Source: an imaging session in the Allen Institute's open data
# A still picture in mouse visual cortex: held, strengthened and, for six minutes, reversed

For 43 minutes, neurons in one mouse's primary visual cortex reliably told apart two patterns of vertical stripes that differed only in which bars were black and which were white. Then the mouse settled into its only long run of the hour, and the two sets of neurons traded places. Cells that had answered the first pattern now answered the second. About six minutes later they traded back. Throughout, the population never mistook vertical for horizontal.

The likeliest cause is simple: the eye had moved by about one bar. But the episode stood out because of something less expected. These neurons did not stop responding to a motionless picture. They held a detailed record of it for as long as it stayed up, and many grew more active over its first five seconds. This happened in an animal that had not learned to use the picture to earn water.

## The circuit and the experiment

Primary visual cortex (V1) receives signals from the retina by way of the thalamus. They arrive mainly in layer 4 and pass up to layers 2 and 3, which send them on to other cortical areas. In the textbook account, a "simple" cell needs light and dark bars of the right orientation in exactly the right place. A "complex" cell needs the orientation but tolerates changes in bar position, which is called phase.

The mouse was a 100-day-old male carrying the calcium indicator jGCaMP8s, targeted to cell bodies, in excitatory and inhibitory neurons alike. A two-photon microscope recorded eight planes, 45 to 320 µm deep and 400 µm across, each 9.5 times a second. The 1,401 neurons described here span layer 1, layers 2/3 and perhaps the top of layer 4. Most are presumably excitatory. Their activity is given as ΔF/F, the percentage rise of fluorescence above baseline.

The mouse, head-fixed on a running disc, was at the first stage of a change-detection task in which it must earn its water (Groblewski et al., 2020). A stationary grating filled the screen and every 7 to 26 seconds (median 8.5) switched between vertical and horizontal, with no blank in between. Each orientation came in two phases, each the photographic negative of the other, making four pictures in all. A lick within a second of a change earned water. The first five changes brought a free drop, as did any that followed ten misses in a row. There were 372 changes. Which pair was vertical is taken from the usual display convention.

Unless the long run or the water is at issue, numbers below come from the 43 minutes before the run, when the mouse alternated between rest and slow walking.

## Neurons hold the position of the bars, not just their orientation

Between 2 and 6.5 seconds after a change, well after the initial burst, 89% of neurons still distinguished among the four pictures. Most did so weakly. The picture accounted for 14% of the median cell's variation from one presentation to the next, and for more than a quarter of it in 22% of cells.

This held activity depended strongly on phase. The two vertical pictures were told apart by 48% of cells and the two horizontal ones by 59%. In the roughly 290 cells with the strongest held responses, the negative of the preferred picture evoked a median of only 14% of the preferred response. Under a stationary image, these cells behaved much more like simple cells than complex cells.

Together the neurons were accurate. One second of their activity identified the picture 96% of the time between 2 and 7 seconds after a change, where chance is 25%. In the 38 presentations that lasted well beyond 12 seconds, the late activity was still right 90% of the time. Orientation alone was read essentially without error, even while the mouse sat still.

Cells with opposite phase preferences were intermingled. Cells stacked above one another shared at most a faint bias (correlations of 0.03 or less), and it vanished when the glow of surrounding tissue was fully subtracted. Selectivity itself survived that subtraction, in 88% of cells. The probable source of the held signal is steady input from light-preferring and dark-preferring pathways, each cell being driven when the bars happen to fit its receptive field. Small eye movements may keep that input fresh.

## During a long run, the vertical patterns traded places

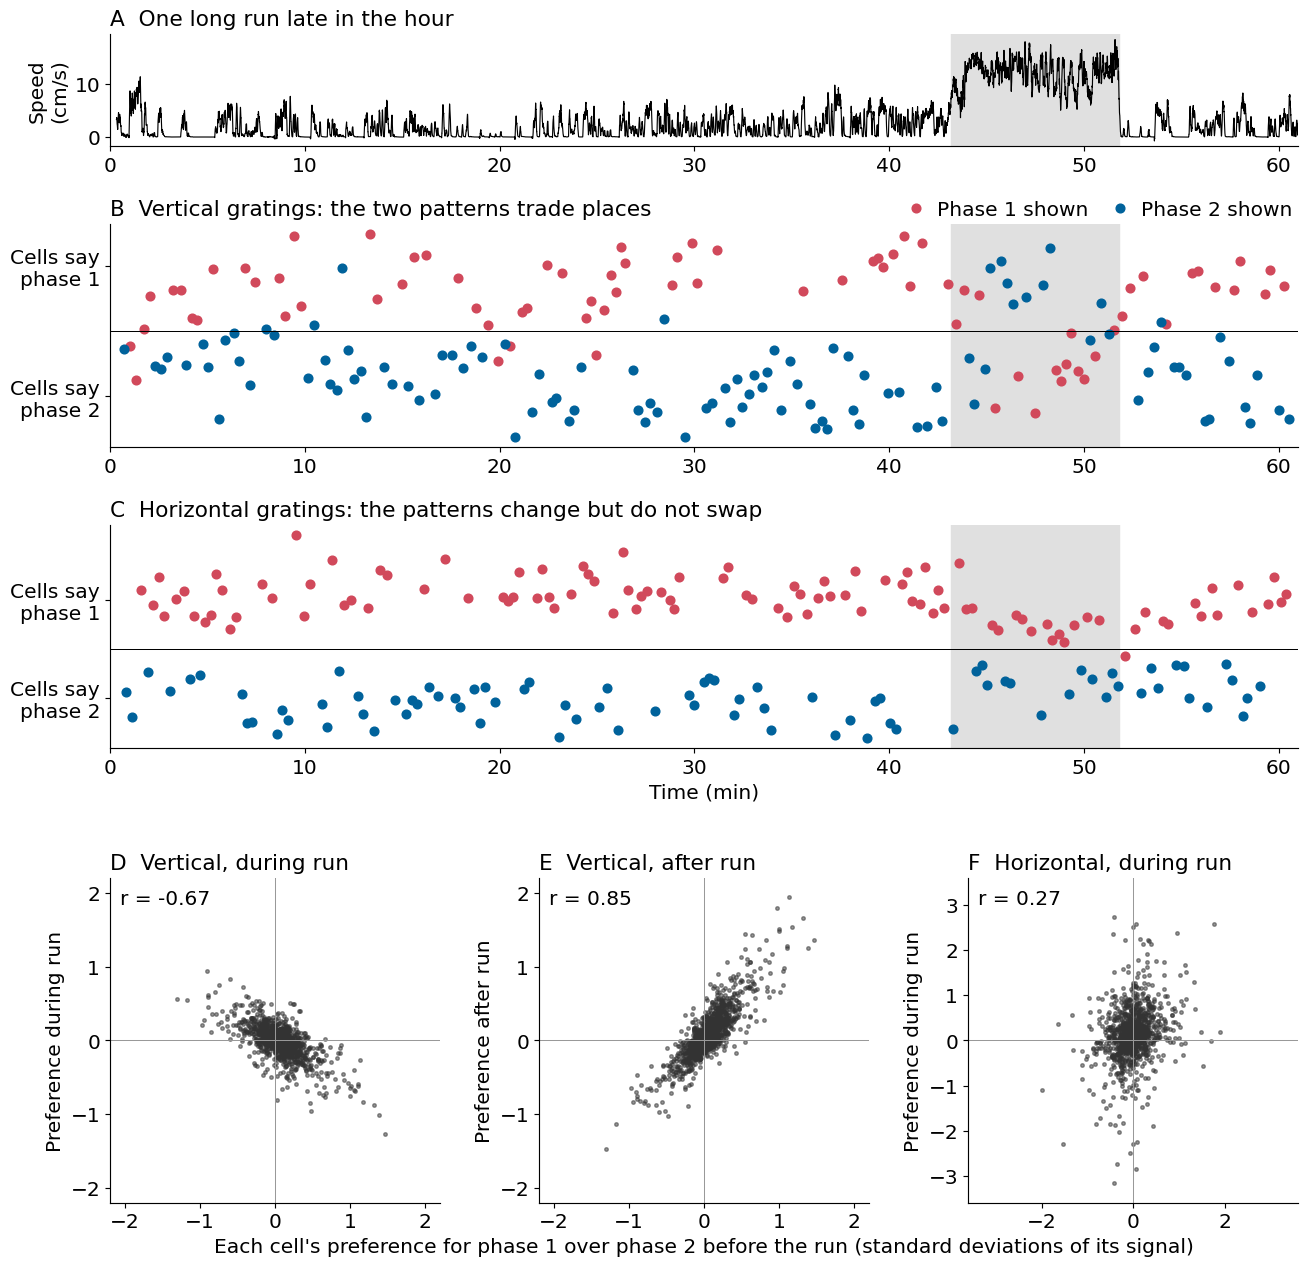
At minute 43 the mouse began to run and kept going for 8.6 minutes at an average of 12 cm/s (panel A, grey). Each dot in panels B and C is one presentation, placed according to which of the two earlier activity patterns it resembled.

Before the run, the population signalled the correct vertical phase on 122 of 131 presentations. During the run it was right on only 9 of 27. The errors began two minutes in and filled a six-minute stretch in which 18 of 19 presentations evoked the pattern belonging to the opposite picture. After the run, 27 of 28 were right again.

Single cells show that this was a reversal and not a loss of signal. Of 672 cells with a vertical phase preference, 77% leaned the other way during the run. Across all cells, preferences before and during the run correlated at −0.67 (panel D; p = 0.016 against shuffled pictures), and the correlation was negative at all eight depths. Afterwards the original preferences returned, at +0.85 (panel E). Orientation was signalled correctly on all 54 presentations during the run.

Locomotion did not always bring a reversal. The first six presentations of the run itself were right, as were 43 of 46 during earlier, much slower walking, although both in the fastest early bout were wrong. Nor did the tissue slip. The focal planes ended within 1 µm of where they began, and the cells kept their relative resting brightness through the run (correlation 0.99).

A sideways shift of gaze would explain it. Moving the eye by one bar width puts black where white was for vertical stripes, while merely sliding horizontal stripes along their own length. Head-fixed mice are known to make rapid eye movements of around 10 degrees, almost entirely in the horizontal direction (Zahler et al., 2021). The rest of this session shows the same asymmetry. Before the run, the population signalled the wrong phase 7% of the time for vertical bars and 0.2% for horizontal bars. In six vertical presentations, and no horizontal ones, it switched clearly from one pattern to the other while the screen stayed the same.

One result does not fit a purely sideways shift. The horizontal patterns never swapped, but they changed substantially, beginning about a minute before the vertical reversal. Horizontal phase preferences during the run were highly repeatable (0.93) yet correlated at only 0.27 with the earlier ones (panel F). They recovered only partly afterwards, to 0.49. A smaller, lasting vertical displacement of the eye could do this, as could a change in pupil or eyelid.

Eye position was not available, so gaze remains an inference from a single episode. What the recording does show is that hundreds of cells can reverse an apparent preference and regain it within minutes, a change that could easily be mistaken for plasticity.

## A fast burst gives way to a slow climb in other cells

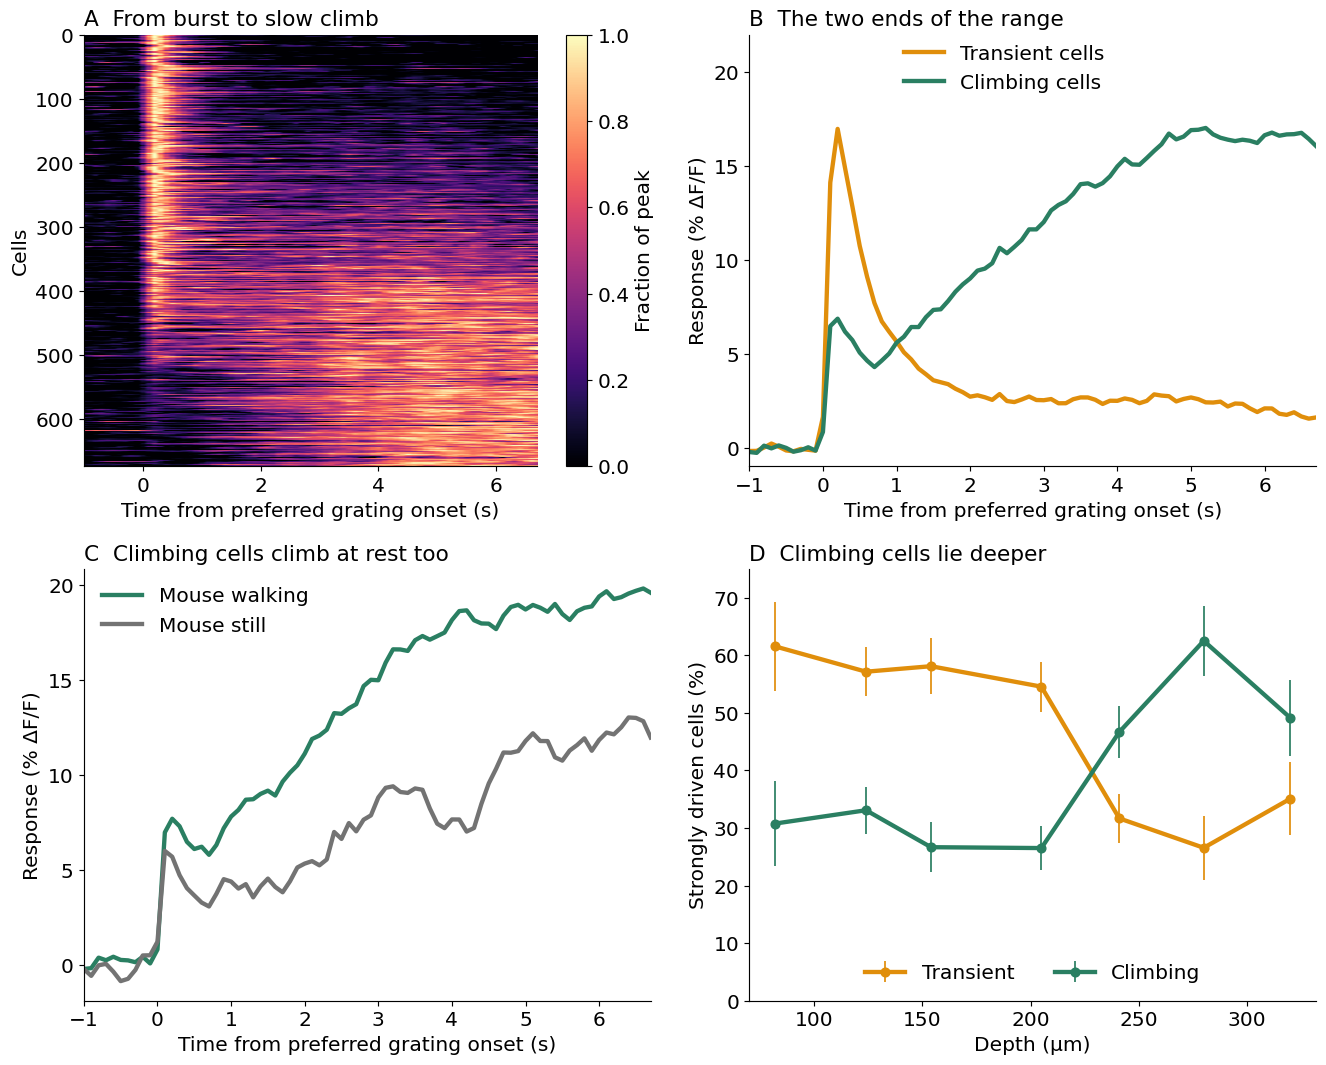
Averaged over all neurons, a change looked unremarkable. Activity jumped from 3.3% to 7.2% ΔF/F, dipped to 2.3% between one and two and a half seconds, and returned to its starting level by five. That average hides two opposite behaviours.

Among some 650 strongly driven cells, 47% were transient, ending with less than half of their initial response. Another 37% were climbing cells, brighter after several seconds than at onset. The two kinds are ends of a continuum (panel A), but each cell kept its place on it, with a correlation of 0.94 between separate sets of trials. On trials not used to classify them, transient cells peaked at 17% and fell to 2%. Climbing cells rose from 6% at one second to 17% at five, and then levelled off (panel B).

The picture was therefore carried by a changing cast. The pattern of phase preferences in the first half second correlated at only 0.36 with the pattern five seconds later, although each was repeatable at about 0.85.

The climb was not sluggishness of the indicator. The same cells lost half their signal within 0.3 seconds when their picture disappeared, and their inferred firing, after a brief peak at onset, also rose, nearly twofold. It did not require locomotion, since it went from 4% to 12% on trials when the mouse stayed still (panel C). It was already present in the first third of the period before the run. Anticipation of water is an unlikely cause, because each cell climbed for its own picture and the mouse had not learned the task.

Most climbing cells were not late to receive input, although about a third had no clear initial burst. As groups, both kinds began responding about 45 ms after the screen changed and reached half of their initial peak at 60 to 65 ms, times that are uncertain by at least 10 ms. Individual transient cells kept a repeatable order, most reaching half height between 50 and 145 ms. They were earliest at 205 to 241 µm (about 60 ms) and later at 82 µm (84 ms), as expected of activity spreading upwards. The few transient cells at 280 and 320 µm, nearest the input layer, were also late, however, so the order was not a simple sweep from the bottom.

Depth also predicted the time course (panel D). Climbing cells made up 29% of strongly driven cells down to 205 µm and 51% below that. The difference persisted after full subtraction of the surrounding glow.

Other work, using drifting gratings, found that about as many layer 2/3 pyramidal cells gain sensitivity over ten seconds as lose it. It traced the loss to parvalbumin interneurons and the gain to a subset of somatostatin interneurons (Heintz et al., 2022). Here a similar division appears with no stimulus motion. A reasonable guess is that each change recruits inhibition that wanes over several seconds and gradually uncovers steady excitation. The dip in average activity fits that idea, but inhibitory cells could not be identified here.

## The departing picture leaves its negative

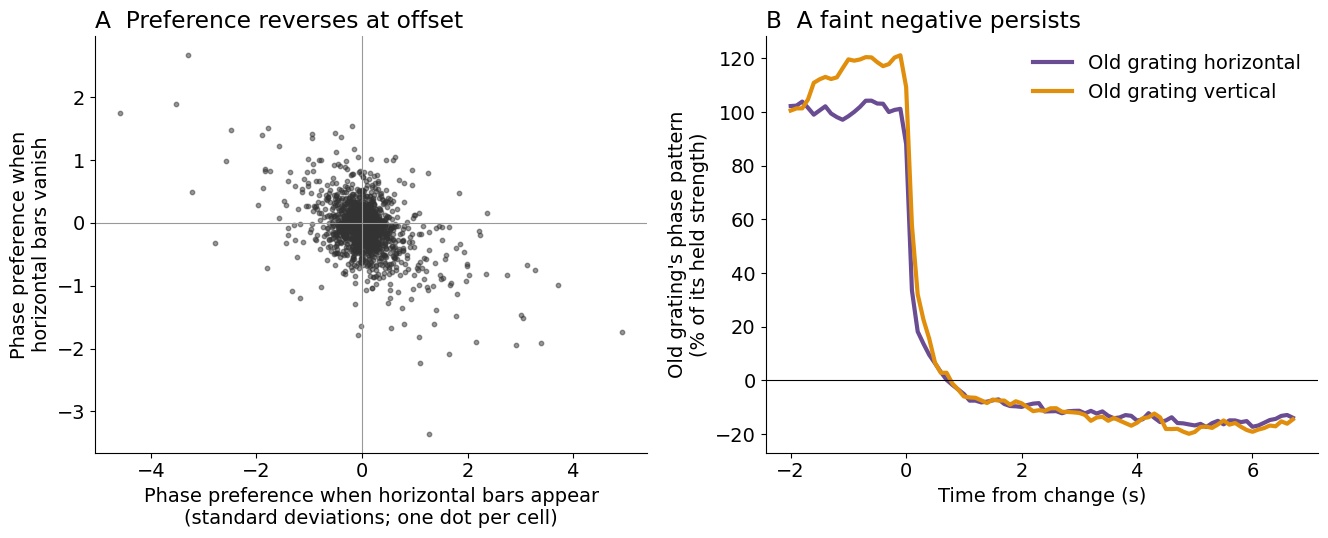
The burst at a change reported what had gone as well as what had come. With the new picture held constant, inferred firing 0.2 to 0.5 seconds after the change revealed the phase of the old one on 92% of trials when it had been horizontal and 81% when it had been vertical. Chance is 50%.

This trace was inverted. A cell that burst when one phase appeared tended to burst when the opposite phase vanished (panel A). Across cells, preferences in the first third of a second after appearance and after disappearance correlated at −0.46 for horizontal bars and −0.35 for vertical bars. These values compare levels of fluorescence, in which lingering calcium would preserve the old pattern, not invert it. The inversion also held in inferred firing, at −0.39 for both orientations.

The probable mechanism is that early visual neurons respond to local changes in brightness. Removing a dark bar brightens a patch of retina much as adding a light bar does, so the burst approximates the new picture minus the old.

More surprisingly, a faint negative outlasted the burst (panel B). The old picture's held pattern faded within a second and then turned over. Between 4.5 and 6.5 seconds into the next picture, cells that had preferred the old phase were still slightly less active relative to cells preferring its opposite. This residue was 15 to 17% of the size of the original phase signal and exceeded every shuffle of the pictures. The phase of the picture yet to come, which serves as a control for slow drift, showed little or no such effect. The residue resembles a negative afterimage. It could arise from adaptation in the retina or from fatigue in the cortical cells themselves, and this session cannot separate the two.

Other effects of history were weak. Doubling the time spent on the old picture enlarged the next burst by about 12%, too little to tell from chance. Having seen the same picture two presentations earlier made no detectable difference.

## A slow walk roughly doubles the held signal

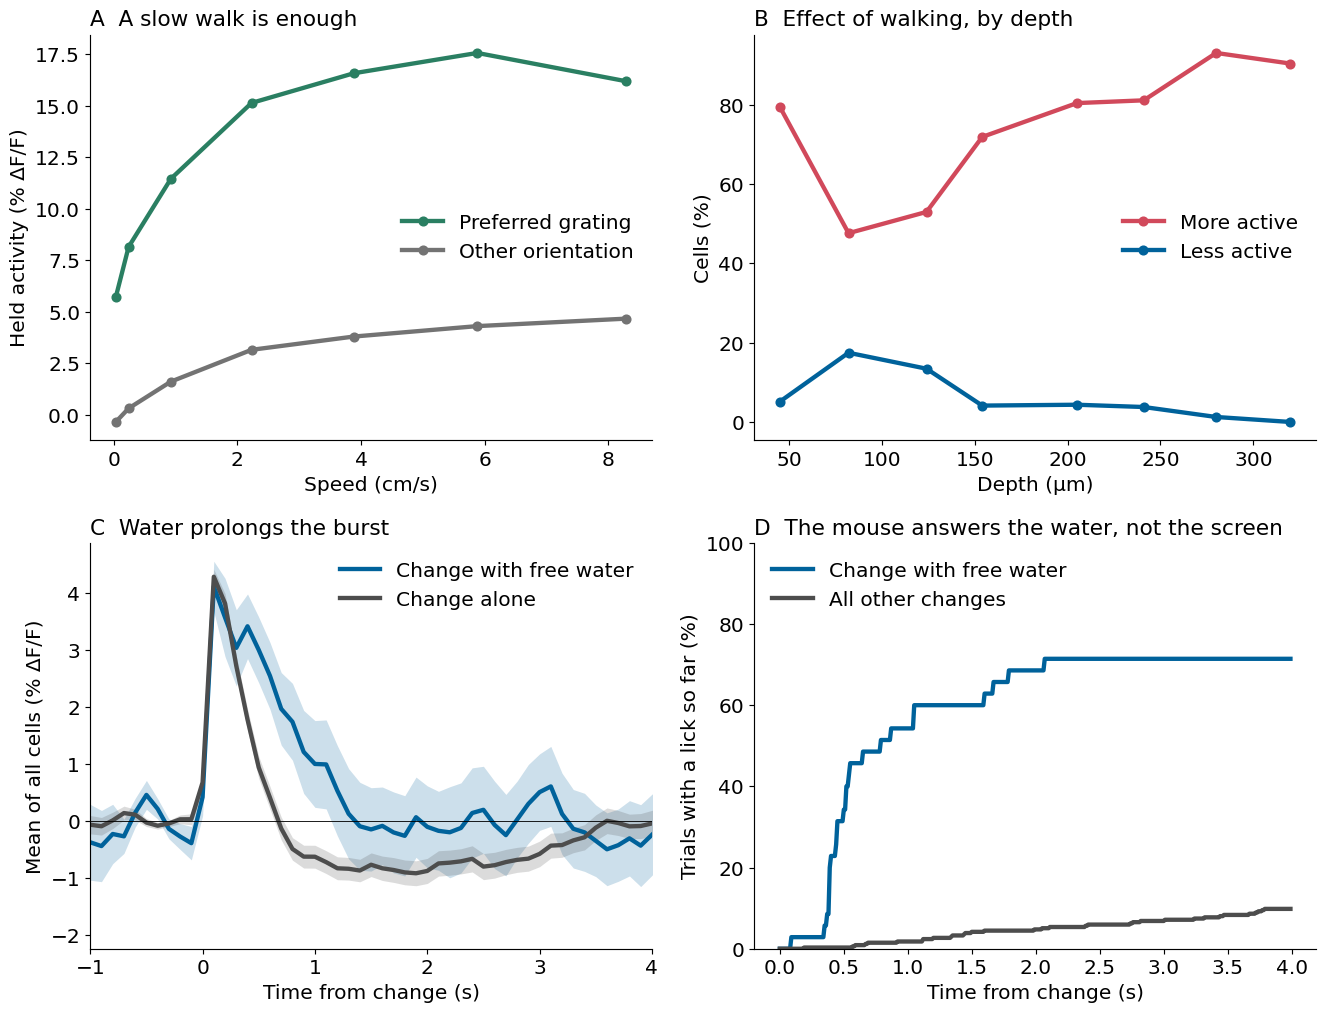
When the mouse went from rest to walking, at an average of only 4.5 cm/s, tuned cells raised their held activity from 6% to 16% for their preferred picture. For the other orientation they went from zero to 4%. The gap between the two therefore roughly doubled, and it did so in inferred firing too. Most of the increase was complete by 2 to 4 cm/s (panel A). Cells whose preferred picture was already on screen became more active at 24 of 25 isolated starts of walking. The population's initial burst gained less, about a third.

Walking excited 73% of neurons and suppressed 6%. With the surrounding glow fully subtracted, the figures were 56% and 11%, so some of the apparent excitation is shared background. The effect varied with depth (panel B). At 82 to 124 µm, 51% of cells were excited and 15% suppressed, whereas at 280 to 320 µm the figures were 92% and 1%. The difference survived the subtraction, at 41% against 75% excited. Climbing cells were excited more often than transient cells, 84% against 62%.

The 39 cells at 45 µm, presumably layer 1 interneurons, stood apart. Only two were strongly driven by the gratings, but 31 became more active with walking. They appear to follow the animal's state more than the screen.

Walking also loosened the cells from one another. At rest the population rose and fell in shared surges, and during walking the average correlation of fast fluctuations between cells halved, from 0.050 to 0.023. Most of that correlation was shared with the surrounding glow, but what remained without it also halved, from 0.014 to 0.007.

Increased visual gain during locomotion is well established. It is often attributed to VIP interneurons releasing pyramidal cells from inhibition, although several inhibitory classes become more active during visual stimulation and running (Pakan et al., 2016). The early saturation here suggests a switch of arousal state more than a measure of speed. Extra jitter of the image on the retina during walking could also contribute.

## The cortex registered the changes, but the mouse answered the water

The mouse earned water on 6 of 337 changes, or 1.8%. That is no better than its rate of about 3% for licking in any later second. It was nonetheless willing to drink. It licked within a second on none of the first 8 free drops but on 19 of the following 27, typically 0.45 seconds after the change (panel D). It seems to have picked up the sound or feel of the delivery during the session, without linking it to the screen. It may still have noticed the changes, since during the long run it slowed briefly, by about 2 cm/s, a third of a second after them (p = 0.02).

V1 reflected both the change and the water (panel C). The visual burst was the same size with and without free water, 4.1% against 4.3% above the preceding level. About a quarter of a second after the valve opened, a second wave followed. It was weak and widespread, clearly exciting roughly 100 cells (7%) across all depths and suppressing almost none. With the surrounding glow fully subtracted, about 40 remained.

This wave need not signal reward. Drops provoked licking and shifts on the disc, and only about 30 cells stood out once the mouse's speed was taken into account. The cells involved overlapped with those active around unrewarded licks (pattern correlation 0.32), and no clear wave followed the 11 drops that drew no lick within two seconds. Arousal and movement could explain it.

In this one animal, poor performance was not caused by a lack of visual information in V1. The upper layers marked a change within about 60 ms, kept a trace of the old picture and held the new one for many seconds. What remained to be learned presumably lay in connecting those signals to licking. Orientation, the feature the task rewards, was also the one the population kept reporting correctly when its code for bar position reversed.

## Sources

Groblewski et al. (2020), Frontiers in Behavioral Neuroscience, PMC7324787. Heintz et al. (2022), Nature Communications, PMC8873261. Pakan et al. (2016), eLife, PMC5030095. Zahler et al. (2021), eLife, PMC8747496.

